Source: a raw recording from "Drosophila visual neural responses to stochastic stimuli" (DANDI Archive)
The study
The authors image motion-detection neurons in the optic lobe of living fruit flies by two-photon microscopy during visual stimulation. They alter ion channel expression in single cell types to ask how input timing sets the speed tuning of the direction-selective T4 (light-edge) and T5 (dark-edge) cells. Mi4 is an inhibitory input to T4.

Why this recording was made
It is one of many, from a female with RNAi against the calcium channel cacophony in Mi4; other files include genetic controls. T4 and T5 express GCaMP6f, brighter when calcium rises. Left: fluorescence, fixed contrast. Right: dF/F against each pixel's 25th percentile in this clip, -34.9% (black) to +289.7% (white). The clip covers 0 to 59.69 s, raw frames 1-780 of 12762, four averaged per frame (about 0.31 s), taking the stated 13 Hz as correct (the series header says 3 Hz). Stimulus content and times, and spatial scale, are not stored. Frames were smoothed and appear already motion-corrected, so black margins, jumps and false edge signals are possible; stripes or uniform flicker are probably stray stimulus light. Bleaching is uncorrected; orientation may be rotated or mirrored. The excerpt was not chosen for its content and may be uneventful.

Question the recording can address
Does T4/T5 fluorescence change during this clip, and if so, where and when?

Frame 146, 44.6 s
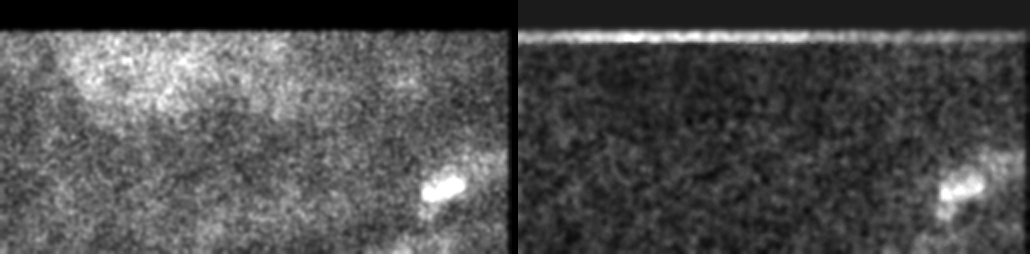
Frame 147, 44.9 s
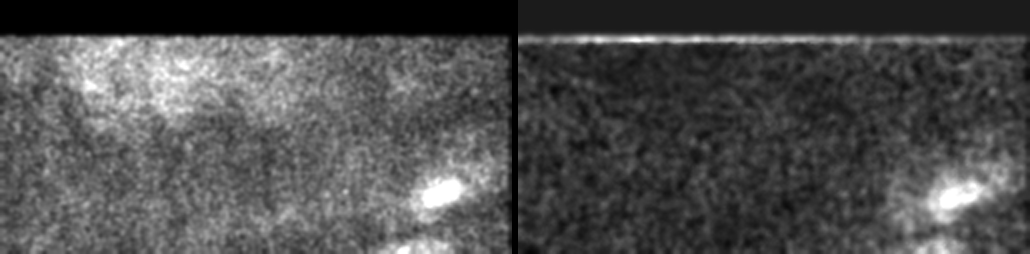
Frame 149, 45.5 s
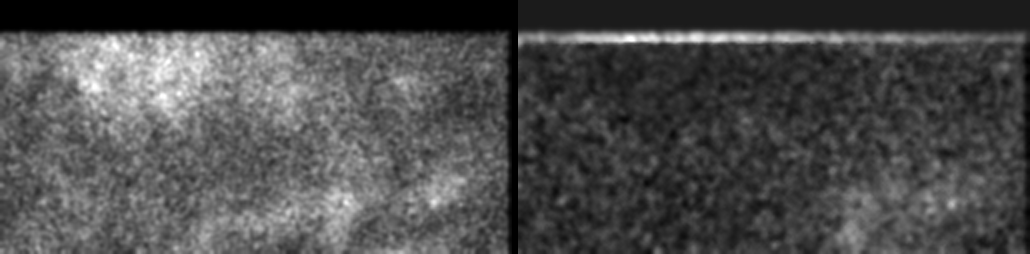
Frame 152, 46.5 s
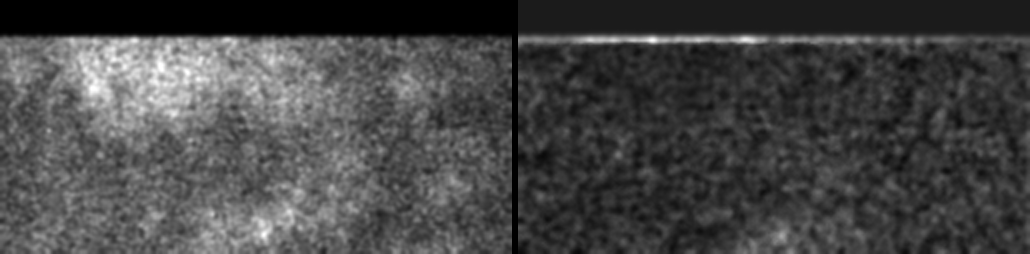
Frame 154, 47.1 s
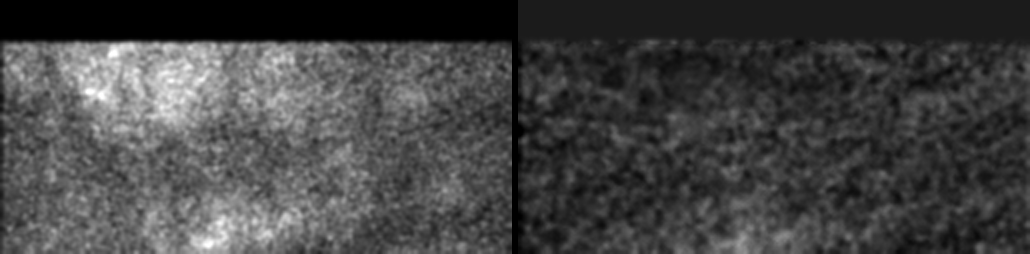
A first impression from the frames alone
One T4/T5 cluster responds strongly in only one of four passages (far side to corner, falling light). Seen: the cluster saturates dF/F at 44.6-44.9 s, then falls to about a third by 45.5 s. The same neuropil gives only weak rises when waves pass at about 14 s (light rising, from the corner), 26.8 s (falling, from the corner) and 32.3 s (rising, from the far side). Known: T5 prefers dark edges and each T4/T5 subtype has a preferred direction. Inference: this is a compact group of T5 terminals of one subtype, driven in its preferred direction while the other three combinations are nearly null. Such strong selectivity in a fly with altered Mi4 would fit T5 not relying on Mi4. There is one passage per condition, so trial variability or a brief depth shift is not excluded.

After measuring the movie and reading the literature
Fly motion-cell cluster prefers one moving edge
In one 60-second recording from one fly, one small patch of motion-detecting nerve endings brightened several times more during one of four inferred passing edges than during the other three, as known dark-edge cells (T5) would, but each edge passed only once and the stimulus was not recorded.

The tests that would prove this claim cannot be run here: repeats of each edge, the stimulus log, a T5-only label and a structural channel. What follows is one cluster in one fly, with one strong event in four passages of one trial each.

T4 neurons prefer moving light edges and T5 moving dark edges, each with four direction subtypes. Stray light rises, falls, rises and falls at about 8, 20, 32 and 44 s here and in five of five other movies. Activity crosses the lower field left to right in the first two epochs and right to left in the last two, with rank correlations of 0.97, 0.74, -0.73 and -0.99; the middle two are noisy. I infer a light and a dark edge in one direction, then both in the other.

The event is real. Net dF/F reaches 1.50 at 44.9 s against at most 0.26 in other passages. Because that ROI was drawn on the event, I chose others without it: the mean-image ROI gives 0.30, 0.19, 0.08 and 1.29, and an ROI chosen on the third passage gives 0.19, 0.10, 0.26 and 0.90. Inside the event-drawn cluster 59 of 60 tiles exceed two-fold and 45 of 60 three-fold. The second patch at the cut border is not like this: 7 of 22 and 2 of 22. Registration and structure are normal at onset and peak, though correlation dips later. The response precedes the main fall in stray light by about two seconds.

I think it is T5 neurites of mainly one direction subtype, about 75% likely. Trial variability is the main rival, and the short excerpt could make a chance response look selective. Averaging, baseline and clipping could not create it.

A same-passage compact cluster occurs in one of five other movies, another RNAi fly, and in none of three controls. Clusters favouring some passage occur in four of five, but image motion weakens three of these. D-dominated tiles are commoner in RNAi flies, yet total dark-edge share does not separate genotypes.

Nothing here tests Mi4. Connectomes list it on T4 and not T5, so selective T5 cells are expected. The nearest paper opened reports T5 layers with edge selectivity near 0.8, and another uses such responses to pick ROIs. What is left as new is only one example in this genotype. The source paper could not be opened.

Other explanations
1) Trial variability or behavioural-state gain during D: about 13%, untestable with one trial. For: D is stronger than B along most of the band. Against: lower-left corner is no stronger in D than in A or C; the excess is local.
2) Depth shift or motion: about 3%. For: correlation dips at 45.2 and 47.4 s; frame shift near 47 s. Against: normal at onset and peak.
3) Stray light: about 1%. Against: field-wide, slow, about 0.3 dF/F.
4) Mi4 knockdown weakening T4 so that mainly T5 remains here: about 3%, untested. Against: light-edge responses in the same fly at lower left (11.1 and 35.7 s).
5) Other cell identity or stimulus (for example other image features instead of edges): about 5%, since no log or label exists.
Mixed T4 and T5 neurites with T5 dominating are compatible with the main account: C's pattern is uncorrelated with D's (r=0.09), while A and B correlate 0.71 with each other and 0.45-0.55 with D.

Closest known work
Nearest: PMC5582866 (opened): T5 responds to brightness decrements in one of four directions, selectivity about 0.8 per layer, also with ON and OFF edges. Same: selective dark-edge response of similar index. Differs: averaged over flies and directions, no Mi4 RNAi.
PMC13211874 (opened): recordings open with ON and OFF edges in four directions, and terminals are chosen by contrast and direction selectivity. Same: such clusters are the routine ROI criterion. Differs: C2/C3 silencing, another stimulus.
PMC7069908 (opened): review; T5 responds to OFF and mostly not ON edges; Mi4 listed for T4, not T5.
PMC6338461 (opened): connectome; CT1 is the only inhibitory columnar input to T5 dendrites. Anatomy only.
Left as new: only that one such cluster is seen in a Mi4-cac RNAi fly, with no test of the manipulation.

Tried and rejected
Circular ROI selection: repeated with ROIs chosen without the event; result holds, smaller. Motion, depth and stray light at onset: not supported. Same selectivity in the second patch: came out against (2 of 22 tiles at 3-fold). Repeat of the D cluster in all RNAi flies: came out against (other3 has none compact). Genotype effect: dark-edge share does not separate groups. Direct response to falling light: the pedestal falls about 2 s later. A coarse band ROI in other3 was dominated by motion and discarded. Processing: averaging four raw frames blurs timing to 0.31 s and lowers brief peaks, but cannot create a local event over about five frames; the 25th-percentile baseline rescales all four passages equally; clipping lowers D. The excerpt (780 of 12,762 raw frames) does matter: it holds one passage per condition, so it could make a chance response look selective. A single optical plane can also make neurites look like a compact cluster. No projection is stated.

